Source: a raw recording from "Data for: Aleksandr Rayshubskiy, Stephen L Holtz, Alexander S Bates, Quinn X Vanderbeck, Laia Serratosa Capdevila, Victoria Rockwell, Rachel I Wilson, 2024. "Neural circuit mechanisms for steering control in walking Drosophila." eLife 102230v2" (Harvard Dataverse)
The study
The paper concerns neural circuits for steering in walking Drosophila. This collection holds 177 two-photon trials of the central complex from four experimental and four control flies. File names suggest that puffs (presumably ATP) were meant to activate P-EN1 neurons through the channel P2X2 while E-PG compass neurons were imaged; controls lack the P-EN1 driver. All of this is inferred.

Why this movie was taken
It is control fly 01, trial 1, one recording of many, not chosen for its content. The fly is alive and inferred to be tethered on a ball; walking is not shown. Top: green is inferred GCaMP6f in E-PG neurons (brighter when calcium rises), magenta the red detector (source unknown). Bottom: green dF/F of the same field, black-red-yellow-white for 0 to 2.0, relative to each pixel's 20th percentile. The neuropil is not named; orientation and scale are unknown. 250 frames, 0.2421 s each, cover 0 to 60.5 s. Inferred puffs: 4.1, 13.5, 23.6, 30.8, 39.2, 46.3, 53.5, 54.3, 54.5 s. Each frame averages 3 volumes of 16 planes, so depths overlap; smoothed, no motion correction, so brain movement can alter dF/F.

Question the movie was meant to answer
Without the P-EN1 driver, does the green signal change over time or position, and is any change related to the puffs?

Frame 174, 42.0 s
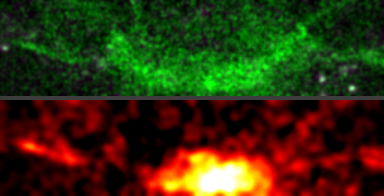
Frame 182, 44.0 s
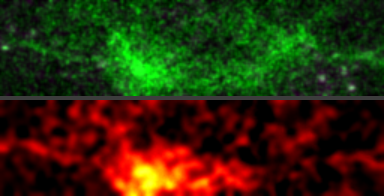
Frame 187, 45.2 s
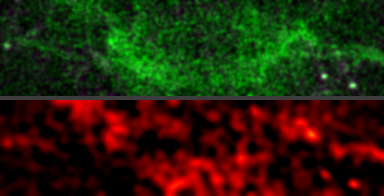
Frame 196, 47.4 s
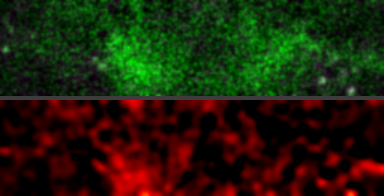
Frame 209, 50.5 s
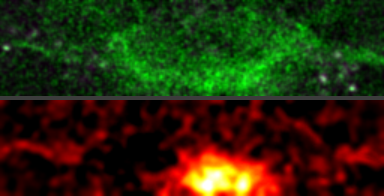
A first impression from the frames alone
Outgoing neurites brighten on different sides during two similar midline bumps. Seen: at 42.0 and 43.0 s the E-PG neurite beyond the recurring patch is clearly raised in both GCaMP6f and dF/F, while the neurite beyond the opposite patch is weak. At 51.8 s, with the peak slightly further beyond the midline, the opposite patch's tip and its lateral neurite are strongly raised and the first neurite is weak. At 50.5 s both sides are modestly raised. Established: neighbouring E-PG cells in the ellipsoid body connect to different bridge halves and send axons to the galls. Inference: a small shift of the bump may change which side's output axons carry most calcium, so a bump that looks almost stationary could send a lateralised output. The notes treat the neurites as general bump outputs and do not compare sides.

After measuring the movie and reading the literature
Side fibres follow different compass positions
In recordings from two flies, fine fibres leaving the same side of the brain's compass brightened for different positions of its activity bump; in the fly of this movie, one fibre clearly differed between two strong bumps, but a swap from left to right was not seen.

Against the claim first: the right fibres of this fly do not differ between the two bumps, its seven bump episodes show no relation between bump position and left-right difference (rho -0.11), and single-plane imaging or tracing, which would settle it, cannot be done here.

Compass (E-PG) neurons carry a bump of activity around the ellipsoid body. The first reader saw thin fibres on the two sides brighten differently in two midline bumps and proposed a lateralised output. After registration the left fibre reaches 2.76 in the 42 s bump and 0.98 in the 51.8 s bump, quiet noise 0.32; the right bundle reaches 1.01 and 0.93. The right tip is higher in the second. So one fibre and one tip differ, in one pair of events; sides do not swap.

Could the data processing have made this? Frames merge 16 depths and three volumes without correction, the brain jerks at bump onsets, and landmarks change by about 20% in opposite directions on the two sides. Landmarks and shifts predict none of the left signal, while ellipsoid-body activity predicts 57%, and the contrast survives their removal. The fibre stays in place and off-fibre controls are weak (0.20 against 0.78). Depth tilt remains possible. Left brightness is also steeply amplitude-dependent, though the two strong bumps are equally bright (2.50, 2.57).

Other flies point to strands rather than sides. In fly17 two strands on the same right side prefer different ring positions and are uncorrelated; as the bump crosses the midline, right-upper, left and right-main peak in that order in 4 of 4 crossings. All four follow puffs. With eight seconds after each puff removed, the same-side difference persists (p 0.010), but one strand's match drops to 0.26. In fly02, without logged puffs, same-side strands differ in 2 of 2 trials, with less stable maps. The effect was not significant in fly01, and fly19 and fly04 were unusable. The count is 3 of the 5 other movies, 2 flies.

Known wiring would produce this. PMC9477501, the nearest paper opened, states that wedges alternate between bridge halves and sort into dorsal or ventral gall, function unknown. That these strands are gall-bound, and what they deliver, is inference. The source-paper passages I read analyse ellipsoid-body sectors and do not describe lateral fibres. What is left as new is live, position-dependent calcium in separate strands of one side, in two flies: a modest example of expected wiring.

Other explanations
1) Depth movement or depth averaging (0.15 as main cause in fly01). For: jerks at bump onsets; left landmark about 18% dimmer and a right one about 23% brighter in the second bump, consistent with a tilt. Against: landmarks, red neurite signal and shifts have no cross-validated power for L or L-R (R2 -0.15, -0.08; EB 0.57, 0.23); with them removed L is 2.24 vs 0.52; left ridge stays within about 1-1.5 px. No single planes: not excluded.

2) Steep amplitude dependence of the left strand plus an event-specific factor (0.15). For: superlinear L at equal position. Against: the two strong bumps have equal peak amplitude (2.50, 2.57) but L 2.76 and 1.22.

3) Side-wide output switch (0.05). Against: right bundle equal in fly01; same-side strands differ in fly17 and fly02.

4) EB glow. Against: off-fibre controls 0.17-0.24 in fly01 and fly17. It remains in fly19 (0.83 off-fibre).

5) Puff-evoked sequence. No logged puff starts either fly01 bump. In fly17 all four crossings follow puffs by about 1 s, so those timings are confounded; removing puff windows leaves a weaker effect.

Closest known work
NEAREST: PMC9477501 (Hulse et al. 2021; passages opened). Same: EB wedges alternate between left and right bridge with a 22.5-degree shift, which it says was confirmed by physiology in the bridge (citing Lyu et al.); all EPGs arborise in the gall, dorsal or ventral by wedge, each compartment's set comprising four tiles 90 degrees apart, function unknown. Left as new: live calcium in lateral strands, with different bump-position preference on one side.

PMC5440168 (Turner-Evans et al. 2017; passages opened): predicts one bridge bump per side; images E-PGs in the gall as a population response to P-EN stimulation in a dissected brain; caption says gall arborisations show no stereotyped pattern. No strand tuning in the passages read.

PMC5306390 (passages opened): model, no neurite imaging. PMC6283239 (passages opened): names and gall compartments. Lyu et al. and Wolff et al. 2015 are cited inside PMC9477501 and were not opened.

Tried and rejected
- Episode test in fly01 (7 episodes with at least 2 still frames) does not support position dependence of L-R (rho -0.11), L/amplitude (-0.29, p 0.53) or R (0.57, p 0.18); a check.
- Upper vs lower strand in fly01's right bundle: p 0.11, 0.19 raw.
- Fly01 right strands have poor EB match in the first half (upper 0.24, lower 0.30).
- Local background removal for close strands contaminated maps (fly17 right upper, fly02 t11 left lower); redone with raw signal, which reversed the fly17 right-upper map.
- Fly19: significant same-side difference (p 0.005) rejected. Right upper off-fibre control 0.83 against 0.90; for right lower the control was set at zero offset, so it is no control.
- Fly02 strand peaks shift between trials and halves (left lower (182,24) then (285,53) in t11); fly02 t14 left-upper off-fibre control reaches 0.39 and right 0.36 vs fibre 0.55.
- First registration attempt failed on a library argument.
- Not testable here: single-plane imaging, tracing to the gall, walking. Fly03 and fly04 t13 not opened. Ten searches, several mostly irrelevant, so absence in print is weak evidence.

